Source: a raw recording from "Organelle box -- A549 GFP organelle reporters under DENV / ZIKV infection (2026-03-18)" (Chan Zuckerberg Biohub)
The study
Live A549 human lung adenocarcinoma cells, each well carrying one GFP-tagged organelle marker, were imaged in 3D every 6 h on a spinning-disk confocal in dengue-infected, Zika-infected and two uninfected wells.

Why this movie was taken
It is one field of many in a systematic collection, not chosen for what it shows. It comes from dengue well C2; fields of a well may overlap and are not independent replicates. Left, grey: GFP-tagged TOMM70, a mitochondrial outer membrane marker, as a maximum projection that may not span the cells' whole depth (reduced in size, gamma 0.7, fixed contrast; the brightest parts can saturate). Right, grey: label-free phase of the same field, one plane, reconstructed from brightfield. 0.353 µm per pixel. Only 4 frames, at 0, 6, 12 and 18 h after the first; filming began a few hours after virus was added, exact delay and dose not given. No channel shows which cells are infected. Cells can move, divide or detach unseen between frames. Bleaching, drift and focus are not corrected. Predicted nucleus and membrane channels are not shown.

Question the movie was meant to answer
Do the TOMM70 signal and the cells' number, shape or appearance in phase change over 18 h in a dengue-exposed well, and how does this compare with the uninfected and Zika wells?

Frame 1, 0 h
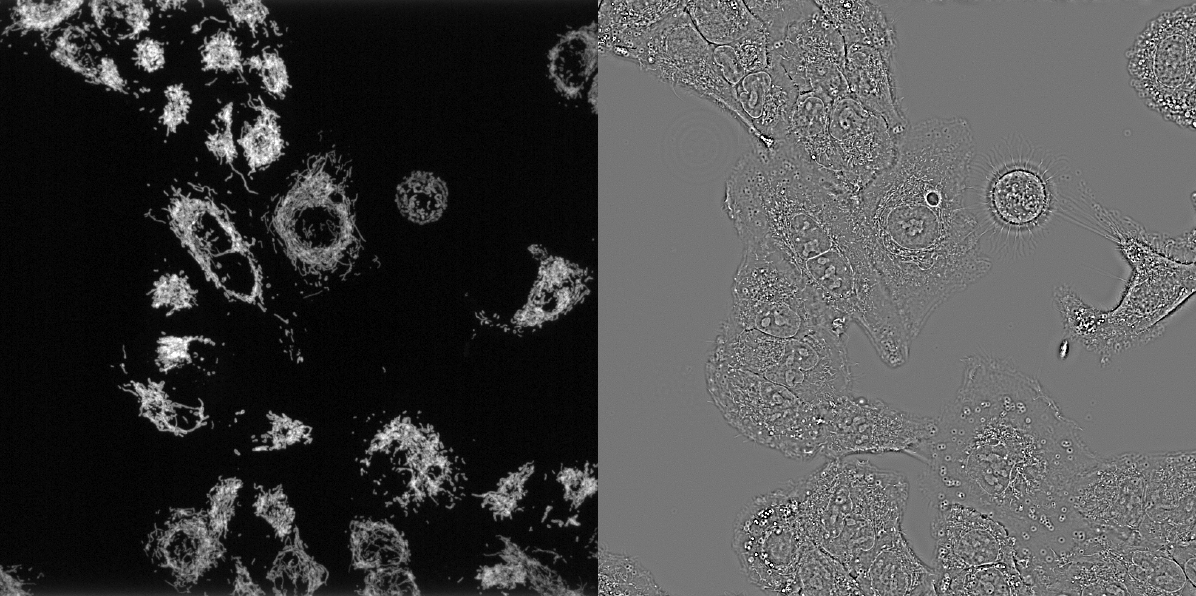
These A549 lung epithelial cells carry GFP-tagged TOMM70, an outer-membrane receptor that helps import proteins into mitochondria and, in other work, also supports antiviral MAVS signalling [PMC12667937]. Mitochondria normally keep fusing, dividing and moving along microtubules, so their shape reflects both metabolism and stress. Dengue replicates on remodelled ER membranes. Published reports conflict: the viral protease cleaves mitofusins and impairs fusion, shown in A549 cells themselves from about a day after infection [PMC4696832], whereas NS4B is reported to elongate mitochondria [PMC6288372]. Either longer or shorter mitochondria could therefore appear here, as could cell death.

A few hours after virus was added, most cells look healthy: they sit in flat, adherent islands with clear nuclei and nucleoli. Their mitochondria form tubules massed around the nucleus, with a few reaching toward the periphery. One large cell has a dense ring of long filaments, while a pair of nuclei shares one mitochondrial outline crossed by a thin strand, either a binucleate cell or two closely apposed cells. A broad, vesicle-rich cell lower down has shorter, scattered mitochondria.

One cell has rounded up, with short mitochondria spread throughout. It is probably in mitosis, though early detachment is possible. This variety already exists at the start, and without an infection marker none of it can be assigned to dengue.

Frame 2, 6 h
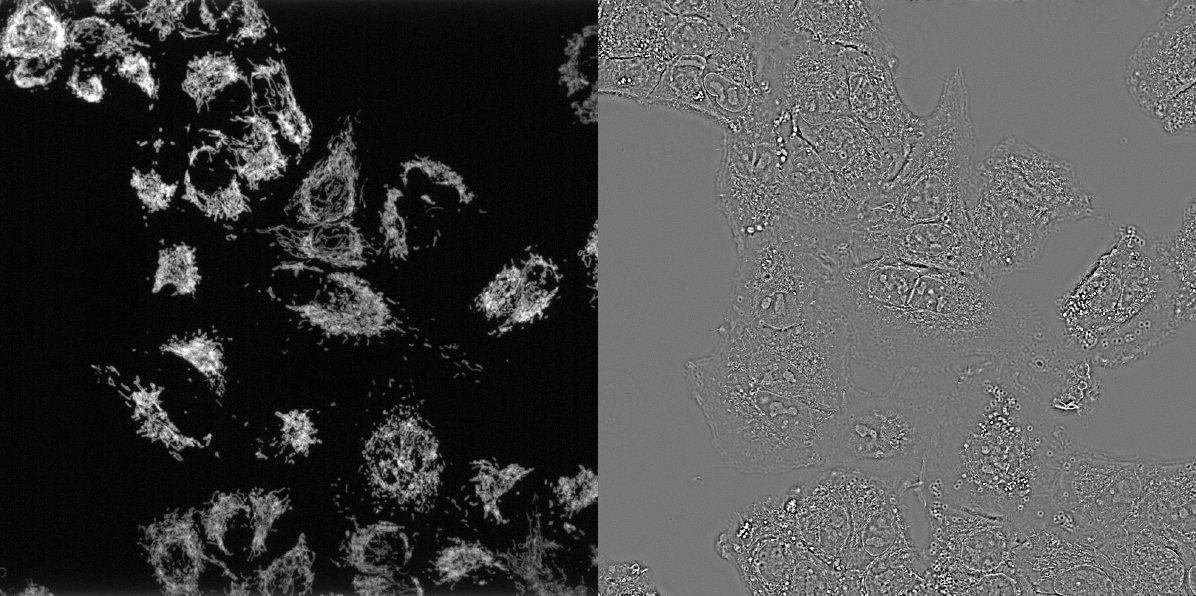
The rounded cell has probably divided, which favours mitosis over early detachment: in its place two flattened cells lie side by side, their mitochondria in separate crescents. Nearby, two smaller cells with the same long, fine filaments now sit where the large ring-bearing cell was, so it probably divided too, although the division itself fell between frames. Cells therefore seem to be still cycling, re-adhering and rebuilding perinuclear networks in the virus-exposed well.

The binucleate cell has moved about 40 µm, to lie against the filament-rich daughters. Its two nuclei still press together along the same straight interface, which makes the match good. Its mitochondria are shorter and massed to one side, leaving one nucleus almost bare, which could reflect migration or an altered fission–fusion balance.

The vesicle-rich cell's central body looks more compact and granular, with short mitochondria scattered around it, suggesting stress; its mitochondria still cover about the same area, so it has not yet collapsed. That phenotype began before this interval and is not specific to dengue. Most other cells keep tubular networks, with no field-wide fragmentation, elongation or cell loss.

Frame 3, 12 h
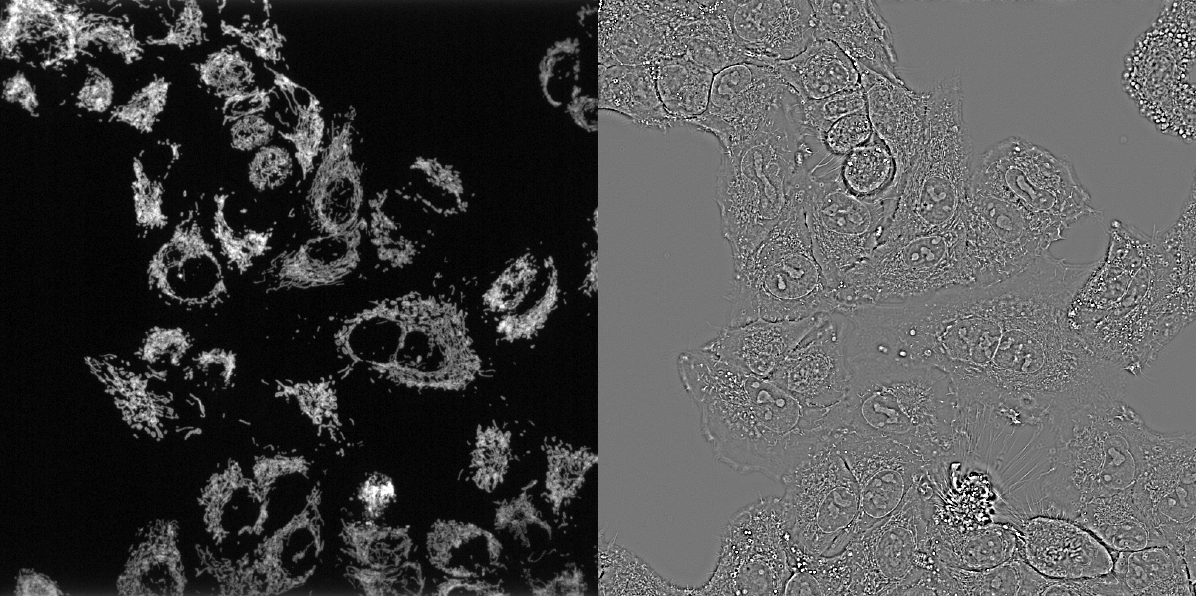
The vesicle-rich cell has collapsed, the clearest sign of injury so far. Its broad body is now a small, dense granular mass, with thin strands, probably retraction fibres, fanning over the area it occupied. Its mitochondria are packed into one bright clump covering roughly a third of their earlier area. The clump's summed signal has not risen, although its brightest parts saturate, so packing explains the brightness without more TOMM70. Death and detachment are likely, but dengue, another stress and background death remain possible.

Right beside it, a cell is caught entering mitosis: its nuclear outline and nucleoli have gone, rod-like condensed chromosomes fill the middle, and the mitochondria form a shell around them. This is the most direct evidence of cycling in this dengue-exposed well.

The binucleate cell has recovered tubules around both nuclei, with a strand running between them, so its earlier lopsided network was reversible. The two long-filament daughters keep their fine tubules.

In the upper island, two rounded cells have compact mitochondria and no clear nuclei. They may be fresh daughters, but the lower is larger, about as wide (18 µm) as the cell rounded at 0 h, so it may itself be in mitosis. Elsewhere tubular networks dominate, without widespread fragmentation or cell loss.

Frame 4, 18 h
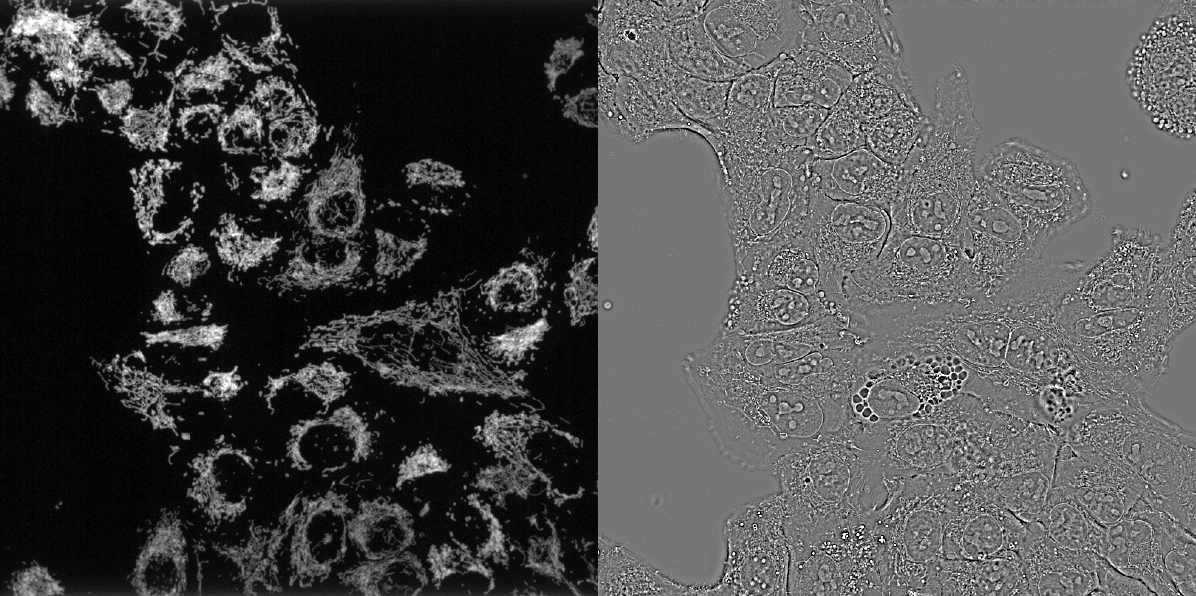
The binucleate cell has spread into a broad triangle, and its mitochondria now run as long, roughly parallel filaments into the corners, with thin strands across its nuclei. Spreading along microtubules probably explains much of this. Reduced fission or more fusion could contribute, and some work reports elongation by dengue, but one cell that has already changed shape repeatedly cannot show that.

Just below it, a cell that was only finely granular has filled with round, clear vacuoles about 2–3 µm wide, ringing its nucleus and mitochondria. They look optically thinner than the cytoplasm, which favours fluid-filled compartments (swollen ER, endosomes or lysosomes) over lipid droplets. Its TOMM70 network remains tubular, on the same side of the nucleus as before, so it is stressed rather than clearly dying.

The collapsed cell has left its place, fitting detachment, and neighbours now cover the gap. About 45 µm away, a round body full of clear vacuoles overlaps the binucleate cell's edge with almost no TOMM70 signal. It may be a corpse remnant, perhaps being engulfed, or vacuoles of the binucleate cell itself.

The condensed chromosomes are gone, and interphase cells fill that spot, consistent with a completed division. The rounded pair in the upper island has been replaced by compact, nucleated cells, again favouring mitosis over loss. Cells remain numerous and mostly tubular, so injury stays local, and nothing in this field ties it to dengue.

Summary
A549 cells keep their mitochondria as networks that fuse, divide and ride microtubules, so TOMM70 on the outer membrane reports cell shape, division and stress together. At 0 h most cells were flat, with tubules massed around the nucleus. By 6 h a rounded cell and a large cell ringed by long filaments had each probably divided, and the daughters rebuilt perinuclear networks. At 12 h another cell was caught in mitosis with condensed chromosomes, and interphase cells filled its place by 18 h. A binucleate cell moved about 40 µm by 6 h with its mitochondria shifted to one side, then surrounded both nuclei with tubules at 12 h and spread them as long filaments at 18 h.

Injury stayed local. A vesicle-rich cell with short, scattered mitochondria grew more compact by 6 h, collapsed into a dense mass with one bright TOMM70 clump by 12 h, and had left its place by 18 h, when a nearby cell filled with vacuoles. Neighbours covered the vacated area, and the field became more crowded, probably through division and immigration.

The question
The movie answers the first part. Nuclei rise from roughly 35 to 47, counted by eye, and cells cover about 73% of the field instead of 56%. Tubular perinuclear networks dominate in all four frames, without general fragmentation or elongation. Mitochondria occupy about 1.5 times more of the field, while their mean TOMM70 signal falls about 10%; bleaching and saturation are uncorrected. Shape changes come from division and spreading, plus one probable death (collapse between 6 and 12 h) and one vacuolated cell (18 h).

The comparison is only partial. One field from each uninfected well also grew more crowded (cover 66 to 94% and 61 to 84%), with mean TOMM70 down 8–12%, so growth and slight dimming are not dengue signatures. A second dengue field rose from 66 to 81%. Two Zika fields rose from 66 to 84% and 72 to 90%. Loose mitochondrial ends rose most in the Zika fields (20–25%, against 2–18% in dengue and 8–15% in uninfected), and one Zika field had cells with dot-like mitochondria and large clear spaces around the nucleus. So few fields cannot establish a difference, and without an infection marker neither injury nor apparent health can be assigned to dengue; later effects could be missed.

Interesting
1. The two probable daughters of the ring-bearing cell both showed fine, long filaments at 6 and 12 h, but by 18 h the lower one's looked shorter. Network architecture, or a dim TOMM70 level that makes tubules look finer, may pass through division and then fade. Confidence is low to moderate, since the division was unseen. Imaging every 10 minutes and comparing sisters with unrelated neighbours would test it.

2. The vacuolated cell acquired its clear vacuoles between 12 and 18 h while its mitochondria stayed tubular, so swelling may have begun in another compartment. Vacuolation is clear; its origin and any viral cause are unknown. The vacuoles look fluid-filled, and no similarly filled cell was obvious in the uninfected fields, but one cell proves nothing. ER, endosome and lysosome markers, with dengue NS3 or double-stranded RNA staining, would separate the options.

3. The binucleate cell changed from an encircling to a lopsided, again encircling, then spread network without dying, so cell geometry may set mitochondrial layout more than infection does. Confidence is moderate: the straight interface between its nuclei identifies it in all four frames, but it is one cell of unknown infection status. Confining cells on micropatterns, with and without virus, and perturbing microtubules or DRP1 would separate spreading from altered fission.

